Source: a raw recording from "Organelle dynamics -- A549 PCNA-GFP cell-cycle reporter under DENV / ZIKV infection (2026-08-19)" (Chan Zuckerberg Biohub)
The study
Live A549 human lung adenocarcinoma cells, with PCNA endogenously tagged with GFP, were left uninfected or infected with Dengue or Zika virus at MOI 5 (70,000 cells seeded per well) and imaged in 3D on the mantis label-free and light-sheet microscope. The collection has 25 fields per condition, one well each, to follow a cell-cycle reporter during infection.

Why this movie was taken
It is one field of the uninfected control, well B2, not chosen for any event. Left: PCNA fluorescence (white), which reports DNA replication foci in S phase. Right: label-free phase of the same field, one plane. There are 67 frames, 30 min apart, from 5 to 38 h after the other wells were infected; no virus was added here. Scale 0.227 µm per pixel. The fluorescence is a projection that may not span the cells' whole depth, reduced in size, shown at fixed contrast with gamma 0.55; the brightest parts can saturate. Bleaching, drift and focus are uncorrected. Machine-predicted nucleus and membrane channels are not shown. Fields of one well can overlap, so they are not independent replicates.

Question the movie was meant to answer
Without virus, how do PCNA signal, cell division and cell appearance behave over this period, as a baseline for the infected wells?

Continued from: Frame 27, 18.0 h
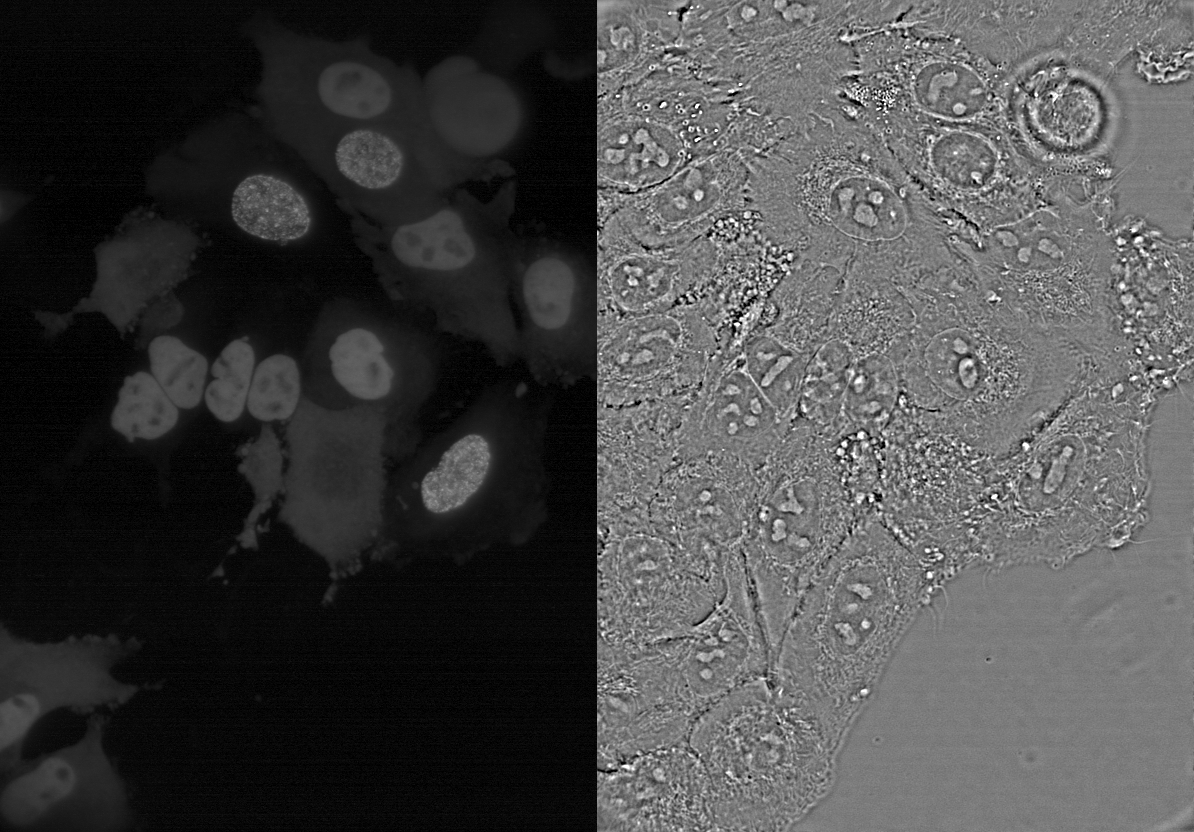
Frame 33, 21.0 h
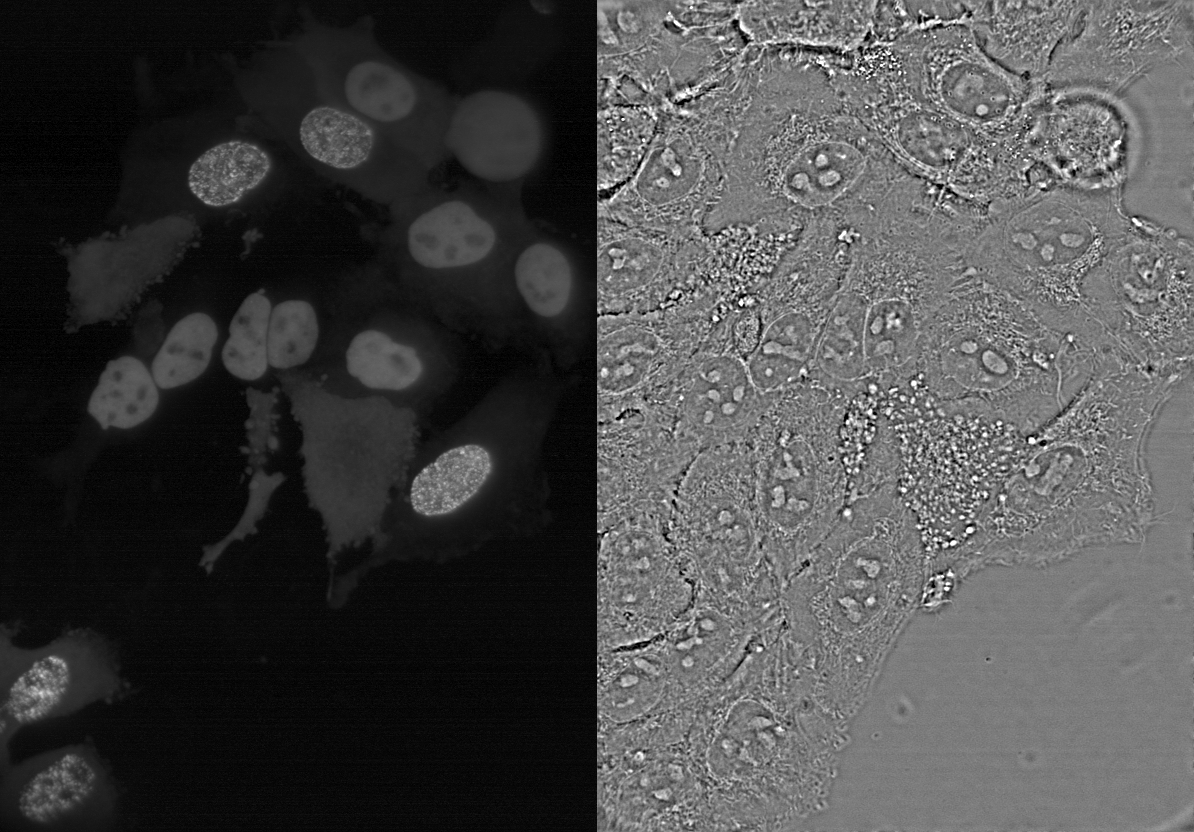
Two neighbouring cells at the lower left enter S phase together. Their nuclei are smooth at 20.0 h, show a few faint points at 20.5 h, and by 21.0 h both hold bright, patchy foci, as clamps load onto DNA. They are the laggard's two daughters, in view ever since they divided by 14.5 h, so G1 lasted about 6 h in each. A dark gap separates much of their cytoplasm, so sisters that appear to be separate cells have entered S in step, probably because they inherited similar cell-cycle regulators.

The three older S-phase nuclei still replicate, 9 to 11 h after starting. The upper-left one has coarser foci and a brighter rim, suggesting a move toward mid S, but none shows late clumps.

The arrested mitotic cell is still round and uncleaved at least 4.5 h after envelope breakdown. That strengthens a spindle-checkpoint delay, although early death cannot be excluded.

The enucleate lobes survive without rebuilding nuclei. The large lower one is again packed with vesicles, as it was just after it formed, perhaps because it cannot renew its proteins. The paired nuclei and the right cell's daughters remain smooth, still without foci.

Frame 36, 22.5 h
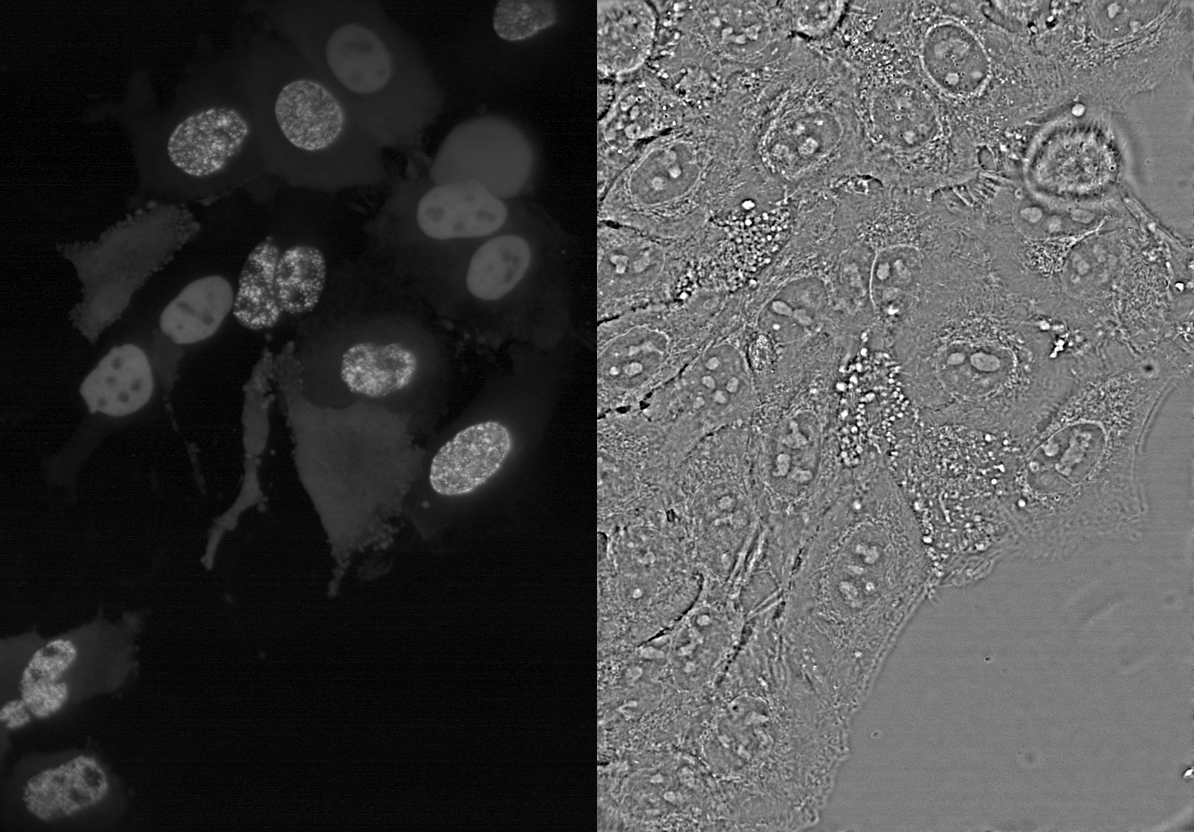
Three more nuclei start S phase together. The touching central pair and the neighbouring lobed nucleus show faint points at 21.5 h and bright foci against dark nucleoplasm by 22.0 h, as clamps move from the free pool onto DNA. The pair advances in lockstep, as expected if both nuclei share one cytoplasm and its S-phase kinase activity. Synchrony alone does not prove that, because the laggard's daughters, apparently two separate cells, started just as closely an hour earlier. If the pair came from a failed partition, the extra nucleus and lost cytoplasm did not block replication, and G1 lasted about 8 h. The lobed nucleus belongs to a daughter born near 8.0 h, so its G1 took about 14 h, against 4 to 6 h in other daughters seen here.

The new foci are patchy from the start, as in the lower-left nuclei. The upper of those is several replicating lobes, possibly after faulty chromosome segregation.

The upper-left older S-phase nucleus has coarser, better-separated foci, consistent with mid S. The two left nuclei and the right cell's daughters remain smooth. The mitotic cell is still uncleaved after at least 6 h, and both enucleate lobes persist.

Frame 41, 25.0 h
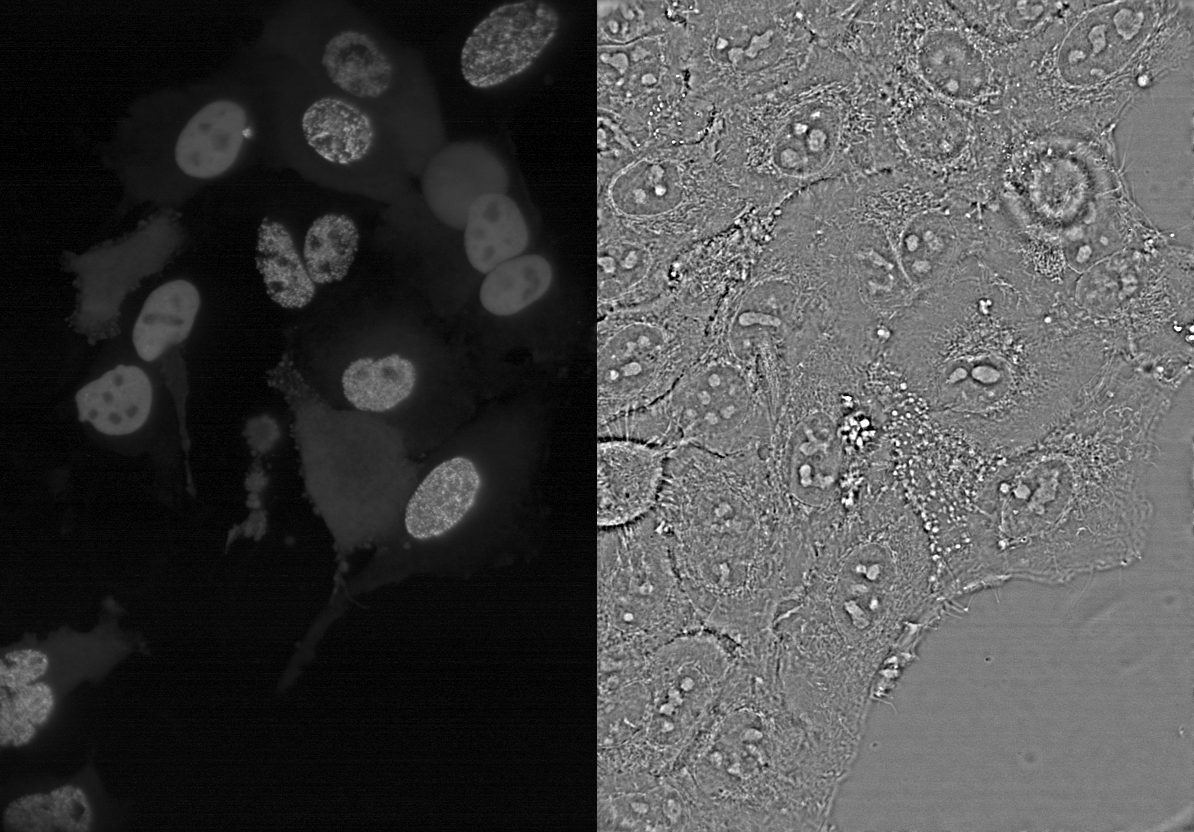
The upper-left replicating cell completes S phase about 14 h after starting. Its foci coarsen by 23.5 h, thin to scattered bright clumps at 24.0 h, and by 24.5 h PCNA is smooth except for one point at the nuclear edge that persists. Clamps are therefore unloading as the last heterochromatin finishes, and the cell is probably in G2. Its two older companions lag: the upper central nucleus now has coarser foci, while the sheet-edge one, its sister cell, keeps dense, fine foci. The dim top nucleus turns granular from about 23.5 h and has foci by 25.0 h, so it is entering S. It had stayed smooth since 5 h, so if it was in G1 throughout, that phase lasted over 18 h.

A narrow, nucleus-free strip beside the large enucleate lobe, a fragment of the same failed division, breaks into beads while its vesicles collapse into a refractile clump. It is probably dying cytoplasm. The large lobe survives and extends a long process, so its cytoskeleton still works.

The arrested cell remains round and uncleaved after at least 8.5 h. A GFP-negative cell at the left rounds by 25.0 h, probably entering mitosis.

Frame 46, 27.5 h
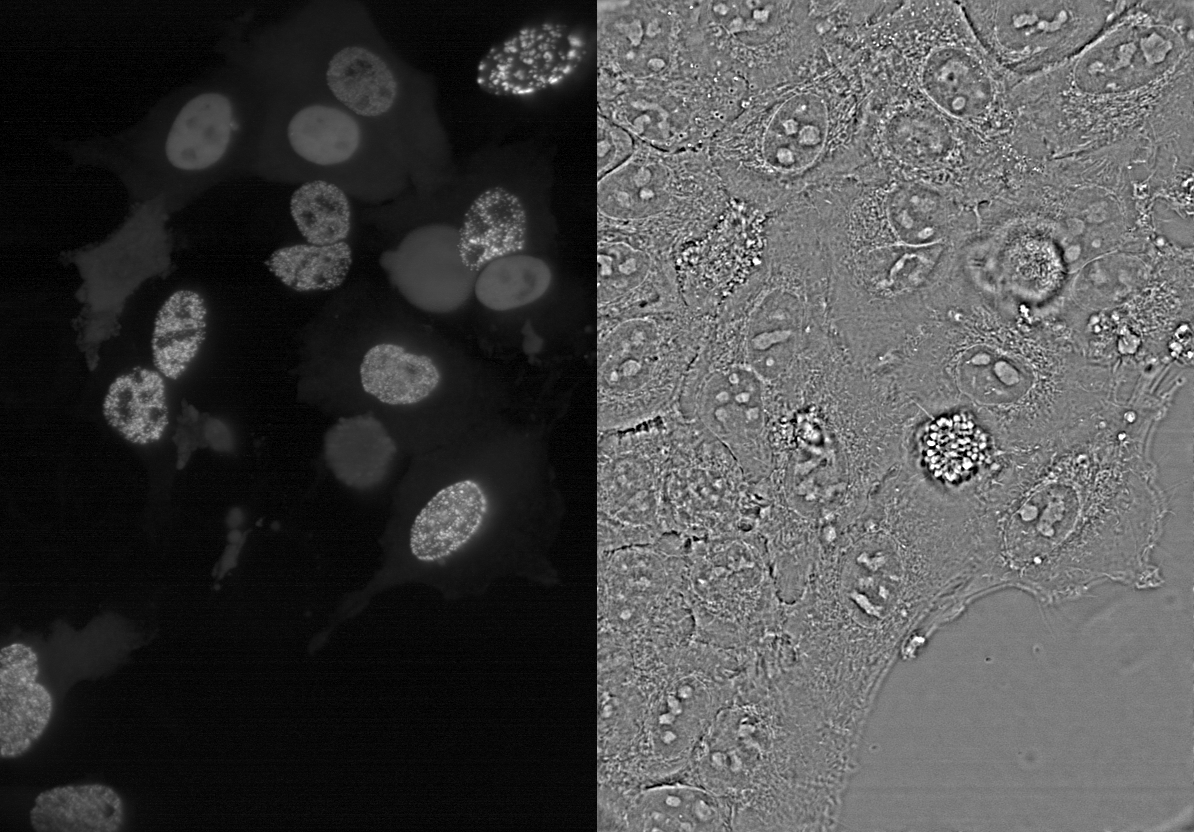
The large enucleate lobe dies about 13 h after it formed. Still spread at 26.5 h, it blebs all over and draws in its edges by 27.0 h, then packs into a refractile ball by 27.5 h. Such cortical contraction resembles apoptosis, which other work shows enucleated cytoplasm can execute. The upper-left lobe survives, still spread.

The two left nuclei start S together, faintly granular at 25.5 h and full of bright foci by 26.0 h, as expected in one shared cytoplasm, although the laggard's daughters managed the same as apparently separate cells. Their G1 was about 11 h. The right cell's daughters, each with its own cytoplasm, split instead: only the upper has foci, at 27.5 h, after a G1 of about 13.5 h. Separate sisters here can therefore stay together or drift apart.

The upper central nucleus finishes replicating after about 15 h, its foci shrinking to peripheral clumps at 26.5 h and PCNA smooth by 27.0 h. The top-right nucleus, already replicating when it came into view at 21.5 h, reaches coarse late-S clumps. The sheet-edge nucleus keeps fine foci.

The arrested cell remains uncleaved after at least 11 h. A GFP-negative cell rounds with a central chromatin band at 26.5 h and probably divides by 27.0 h.

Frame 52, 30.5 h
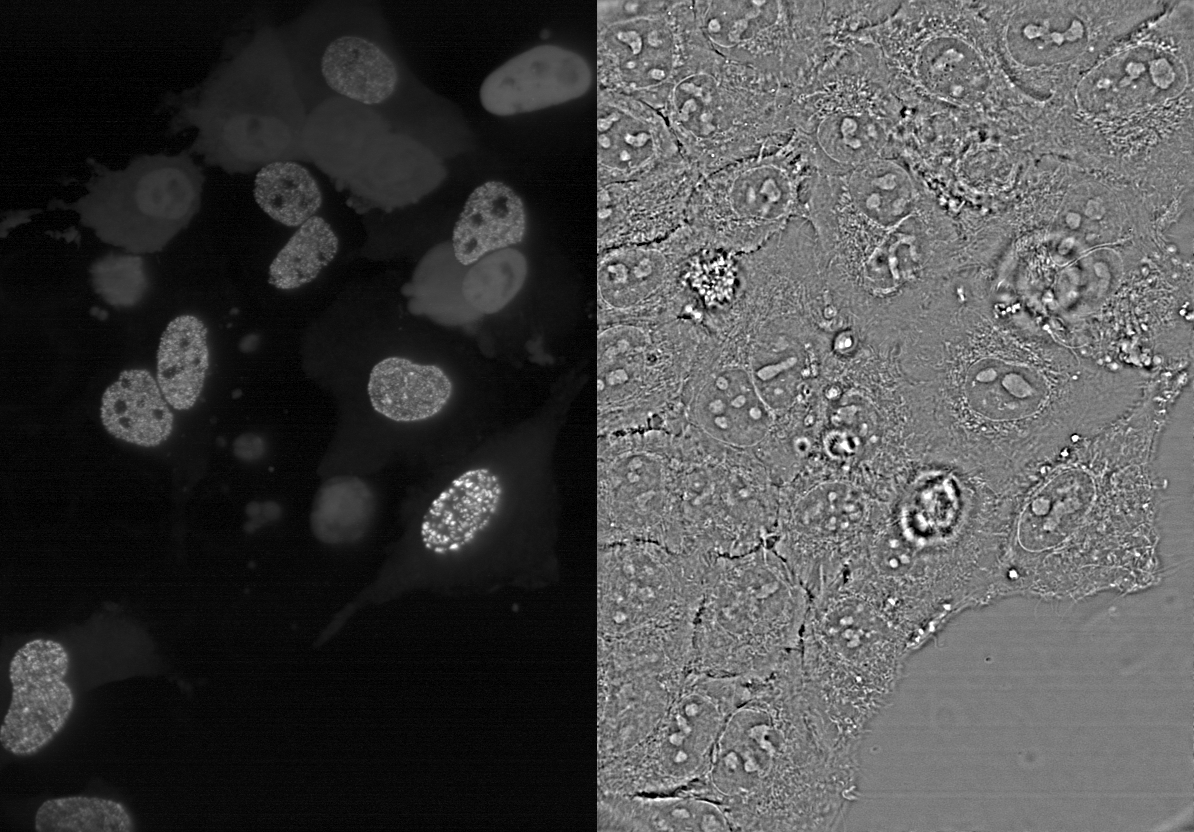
Two older cells of the S-phase group divide after G2 phases of different length. The upper-left cell, about 4 h past its last foci, loses its nuclear envelope and rounds by 28.5 h with a faint PCNA-poor plate. Two blebbing daughters are present at 29.0 h, and each has one nucleus re-concentrating PCNA by 30.5 h, so this partition is normal. This cell was itself born near 6.0 h, so it has run a whole cycle in view: about 4 h of G1, 14 h of S and 4 h of G2, some 23 h from birth to division. The upper central cell follows after a G2 of only about 2 h, rounding at 29.0 h and cleaving by 29.5 h; its daughters still hold mostly diffuse PCNA.

The top-right nucleus finishes S phase, its clumps shrinking to points at 28.0 h and gone by 28.5 h. The sheet-edge nucleus finally reaches coarse late-S clumps after about 18 h.

The upper-left enucleate lobe now dies too, contracting at 29.5 h into a refractile ball by 30.0 h. The two lobes therefore lived about 13 and 15 h, fitting gradual loss of proteins they cannot replace.

The right cell's lower daughter is still smooth. The arrested cell remains uncleaved after at least 14 h, while its neighbours, including two GFP-negative cells contracted at 29.0 h and flat by 29.5 h, pass through mitosis within about an hour.

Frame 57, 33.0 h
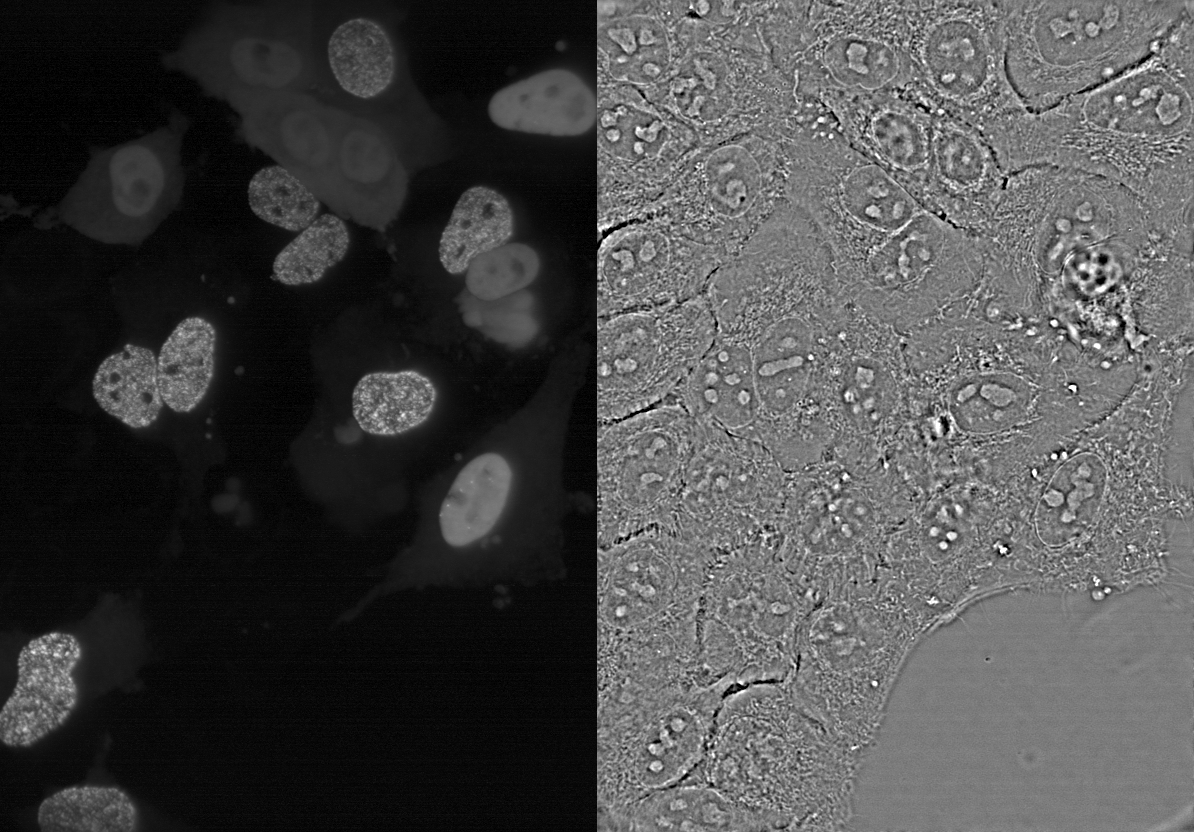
The sheet-edge cell finishes S phase about 20 h after it began, making it the slowest seen here. Its large late-S clumps are still bright at 31.5 h, but by 32.0 h PCNA is smooth and brighter in the nucleoplasm, with a few points left, as clamps unload when the last heterochromatin is copied. Its sister, born with it near 6.0 h, took only about 14 h and had already divided by 29.0 h, so the two have drifted about 7 h apart, mostly during S. The lone central nucleus has coarser foci and a brighter rim, suggesting mid S.

Both dead enucleate lobes lose their refractility and then almost all their PCNA, the lower by about 32.0 h and the upper-left by 33.0 h. Membrane rupture leaking soluble protein fits best, though clearance by neighbours could contribute.

The arrested cell leaves its round shape without visibly dividing. After at least 16 h it becomes irregular and blebby, then granular and vacuolated by 33.0 h. Death during prolonged mitosis is likely, but slippage is not excluded.

The upper central cell's daughter nuclei reform and slowly regain PCNA. They lie so close that furrow regression is possible. The right cell's lower daughter remains smooth.

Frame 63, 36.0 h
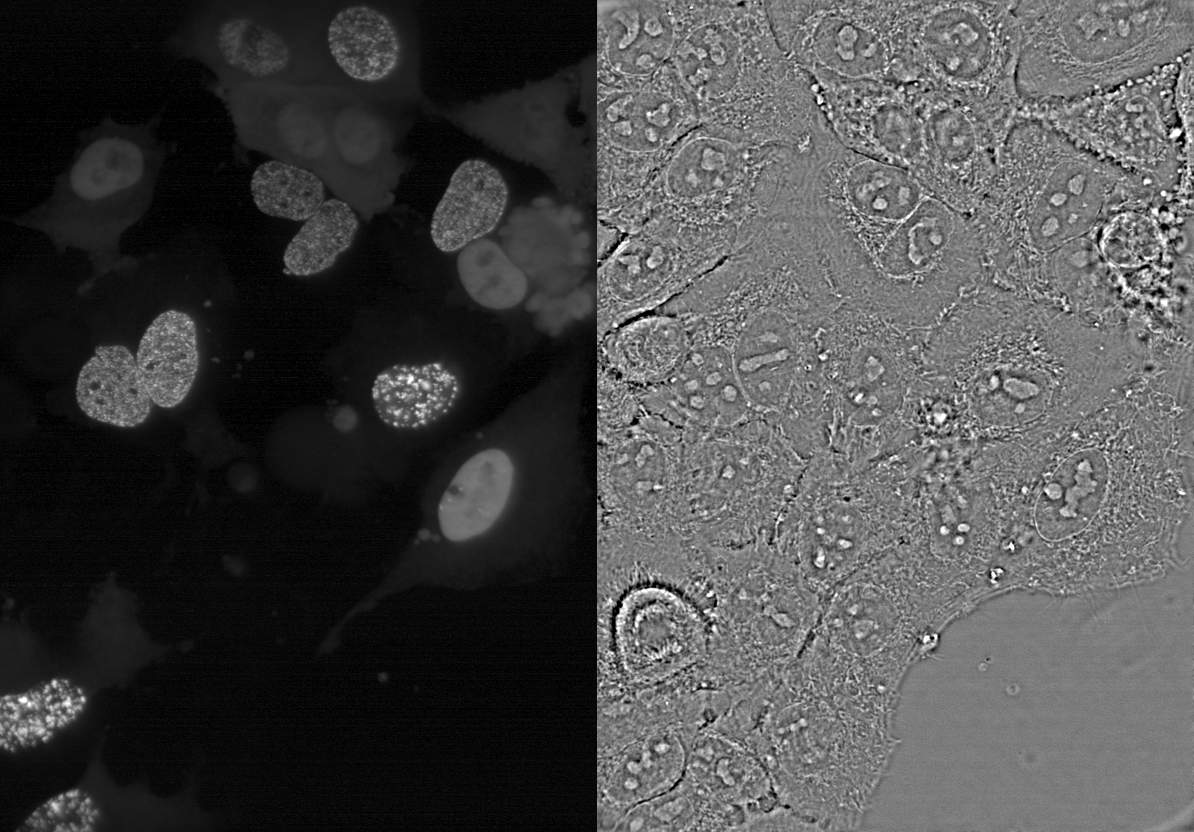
Several cells reach late S as the last of the older cohort divides. The lone central nucleus goes from dense foci at 33.0 h to bright, separated clumps by 35.5 to 36.0 h, as clamps concentrate on late heterochromatin. The two lower-left nuclei do the same together about 15 h after starting S, so they have stayed synchronised.

The top-right cell stays in G2 for about 6 h, then rounds by 35.0 h with PCNA throughout. It appears to divide by 35.5 h at the field's edge; the visible daughter is spreading with PCNA still mostly cytoplasmic. One of the upper-left cell's two daughters, the one nearer the sheet's top, gains foci by about 34.5 h. It was born near 29 h, so its G1 lasted about 5.5 h; its sister is still smooth. The right cell's lower daughter is still smooth 22 h after division, so it may be quiescent.

The arrested cell keeps blebbing and never visibly gathers PCNA into a nucleus, favouring death over slippage; retained PCNA suggests it has not fully ruptured. A round, sharp-edged body inside it from about 35.5 h could be a vacuole, the cell's contracted core or a nucleus that cannot import. The sheet-edge cell stays in G2. Two GFP-negative cells at the left round by 36.0 h, probably entering mitosis.

